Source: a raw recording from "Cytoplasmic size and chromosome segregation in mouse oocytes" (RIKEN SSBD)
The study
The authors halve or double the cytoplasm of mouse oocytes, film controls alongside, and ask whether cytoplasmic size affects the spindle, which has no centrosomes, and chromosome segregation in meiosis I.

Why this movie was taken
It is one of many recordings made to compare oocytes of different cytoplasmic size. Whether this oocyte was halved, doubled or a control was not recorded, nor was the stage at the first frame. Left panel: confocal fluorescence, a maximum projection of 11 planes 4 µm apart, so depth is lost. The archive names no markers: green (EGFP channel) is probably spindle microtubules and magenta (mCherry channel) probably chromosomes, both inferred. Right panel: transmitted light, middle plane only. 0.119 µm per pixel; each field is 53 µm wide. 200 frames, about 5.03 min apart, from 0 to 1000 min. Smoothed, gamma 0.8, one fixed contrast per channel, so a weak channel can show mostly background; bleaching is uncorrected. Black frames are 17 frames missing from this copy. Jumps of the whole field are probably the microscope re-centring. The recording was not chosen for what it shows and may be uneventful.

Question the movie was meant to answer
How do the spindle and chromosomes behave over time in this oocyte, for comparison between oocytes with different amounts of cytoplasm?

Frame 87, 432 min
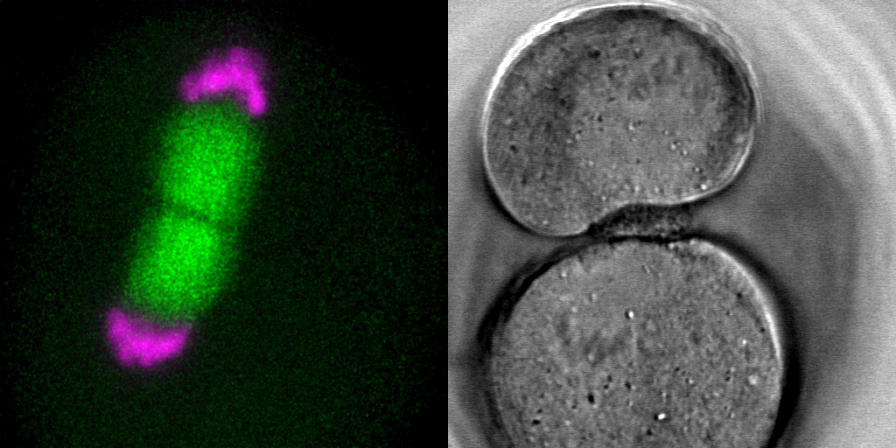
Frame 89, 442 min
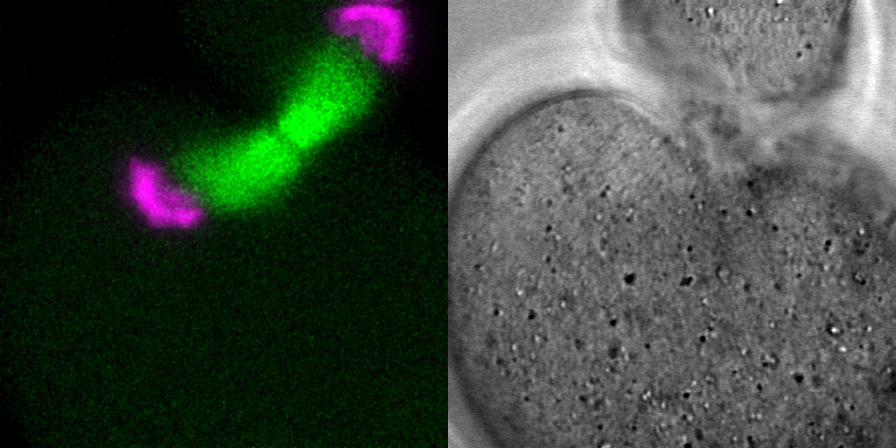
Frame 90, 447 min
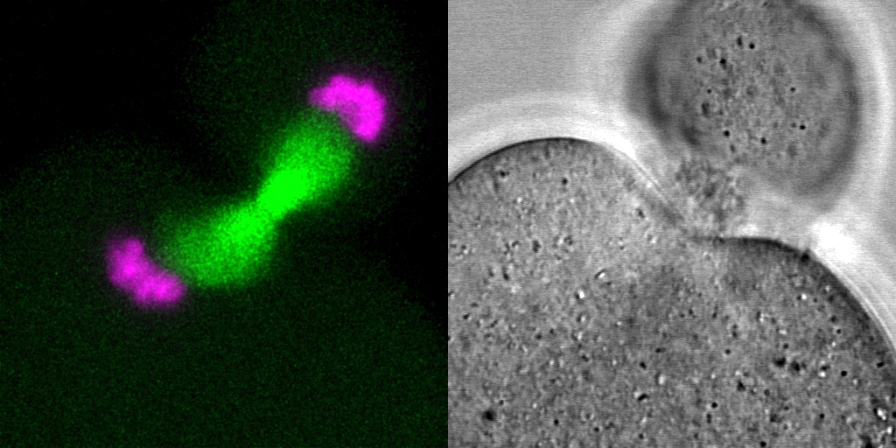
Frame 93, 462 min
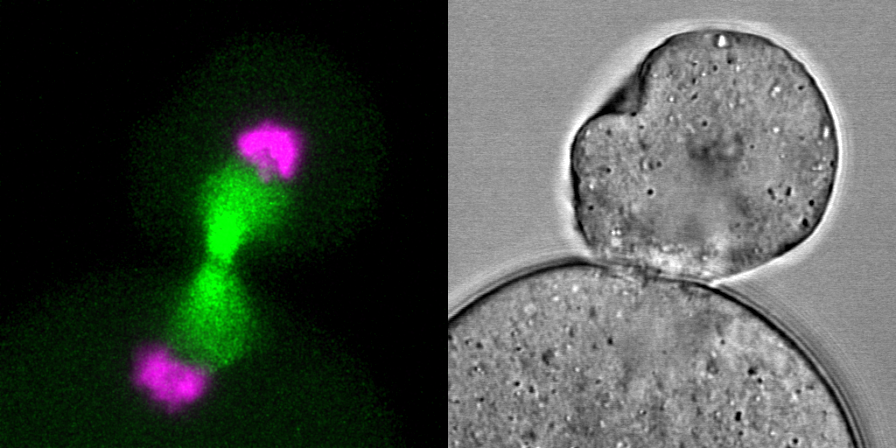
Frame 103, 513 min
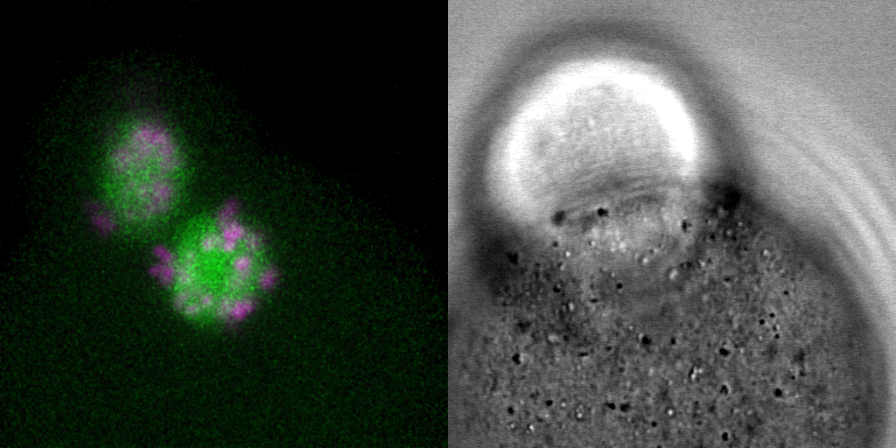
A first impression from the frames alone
The surface bulges over both chromosome sets of a flat-lying anaphase spindle, and one bulge becomes a very large polar body. Seen: two lobes about 20 µm wide at 417 min, each holding a chromosome set, sit above a broad, blurred cell body. They look almost equal at 432 min but resolve by 447–462 min into an egg of 57–60 µm and a polar body of 28–30 µm, about a tenth of the volume. Established: a cortical spindle that is not perpendicular to the surface furrows only the nearer membrane in other mouse oocytes (PMC6168559). Inference: the spindle never stood upright. The egg-side bulge must later have been reabsorbed while the other was pinched off, so asymmetry was settled after furrowing began. What made one lobe win is unexplained.

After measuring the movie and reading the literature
Both ends of a flat spindle bulge out
In one mouse egg cell the dividing spindle lay flat under the surface, which bulged over both sets of chromosomes; one bulge became the polar body and the other sank back within about half an hour, much as already described for the second meiotic division.

What cannot be tested comes first. There is one such cell, seen as a projection and one transmitted plane, without membrane, actin or myosin marker or perturbation. Depth, spindle tilt and mechanism are therefore inferred.

Two clear lobes occur in 1 of 3 divisions. At 412 min the chromosome sets are 8.5 µm apart with no visible furrow; at 417 min they are 23 µm apart, a cleft crosses the spindle middle and each set lies in its own outlined lobe. Both sets show in one transmitted plane over a wider blurred body, so the spindle probably lay flat under a surface facing along the optical axis. Fitted lobes are 19 and 21 µm at 417 min and 24.5 and 26.4 µm at 427 min.

The spindle then bends and by 482 min crosses the neck between egg and polar body. The egg-side bulge stands 11-12 µm above the expected egg outline at 447 min, about 4 µm at 452, 1-3 µm at 457 and nothing by 468. That measurement uses the projected cytoplasm, so a changing focal plane alone does not explain it. Projection plus rolling of the egg could alter apparent height, and the notch lies at the division neck, so some of it may be ordinary egg deformation.

Several results count against the first reading. The polar body is not exceptional: at 24-28 µm it holds 7-10% of the starting volume, and L17, a similar-sized cell, makes one of 25-26 µm. The lobes were not equal; the egg-side one was larger in every fit, so it may have been part of the egg body early. Neither other anaphase movie shows a clear pair, although L17 has an ambiguous hump.

The outcome is not without precedent. PMC8448345 describes, in meiosis II, protrusions over both sets, a furrow between them, rotation, and collapse of one protrusion, the winner being stochastic. PMC6168559 reports early one-sided furrowing over tilted meiosis I spindles and cites claims of a parallel spindle that rotates. The best account is that this meiosis I spindle entered anaphase flat and followed a similar course; whether the molecular cause is the same is untested.

What is left as possibly new is modest: in one meiosis I cell, two deeply separated lobes that still resolve to a roughly 10:1 split. The source paper could not be read, so absence there rests on the record alone.

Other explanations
1. Upright spindle with one protrusion, second lobe an oblique section of the egg: about 8%. For: the egg-side lobe is larger and merges with the egg by frame 88. Against: chromatin of both sets in one plane, both lobes outlined over a wider blurred body at frames 84-86, projected hump of 11-12 µm at frame 90.
2. Near-symmetrical cleavage that starts and then corrects (compare PMC6168559 Fig. 8d with 8f, captions only): about 12%. For: early deep cleft, similar lobes. Against: both ends protrude, and the polar body takes only 7-10%.
3. Hump at frame 90 is egg deformation beside an indented neck, changing apparent height as the egg rolls, not a chromosome-driven lobe: about 20%. For: notch at the neck, rolling. Against: continuity with the lobe at frames 86-88, stepwise decay in the projection.
4. Missing zona, compression or dish contact distorting the surface: about 15% as a contributor; untested. L17, also without an obvious zona, gives no clear pair of lobes.
5. Splice, drift or focus artefact: under 3%.

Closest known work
PMC8448345 (opened), nearest: mouse anaphase II with the spindle parallel to the cortex; the cortex invaginates between protrusions over both DNA clusters, the spindle rotates, one protrusion becomes the polar body and the other collapses at 35-45 min; which wins is described as stochastic. Same: sequence and roughly the time scale. Different: meiosis II, activated eggs.
PMC6168559 (opened): meiosis I; non-perpendicular cortical spindles furrow about 10 min earlier and on the near side only (n=11); with one pole anchored, division is still asymmetric (n=13). Cites findings (ref. 16, Elbaz 2010, not opened) of MI protrusion over a parallel spindle that later rotates. Different: the passages read do not describe both ends protruding with one retracting.
PMC3179692 (opened): meiosis II; cap protrusion and one-sided furrow.
PMC7341875 (abstract only): long spindles and deep furrows reduce asymmetry.
Left as new: in 1 MI cell, both lobes deeply separated before one is lost.

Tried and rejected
A check failed (missing module), rewritten as a check. Free circle fits of the egg at frames 90-98 scattered from 44 to 64 µm; not used. Hand fits at frames 88, 91 and 94 (39.9, 67.5, 54.2 µm) and the frame-90 main-body circle (42.5 µm) disagree with a 58-60 µm egg; not used for size. L17 merged-outline fits failed at frames 144-196, replaced by inscribed circles. First hump measurement included polar body contour, and gave too few points at frame 90; replaced by a check, whose 95th percentiles at frames 92, 93 and 95 still catch stray polar body points, so medians are quoted. Lobe volumes not computed because depth is unknown.

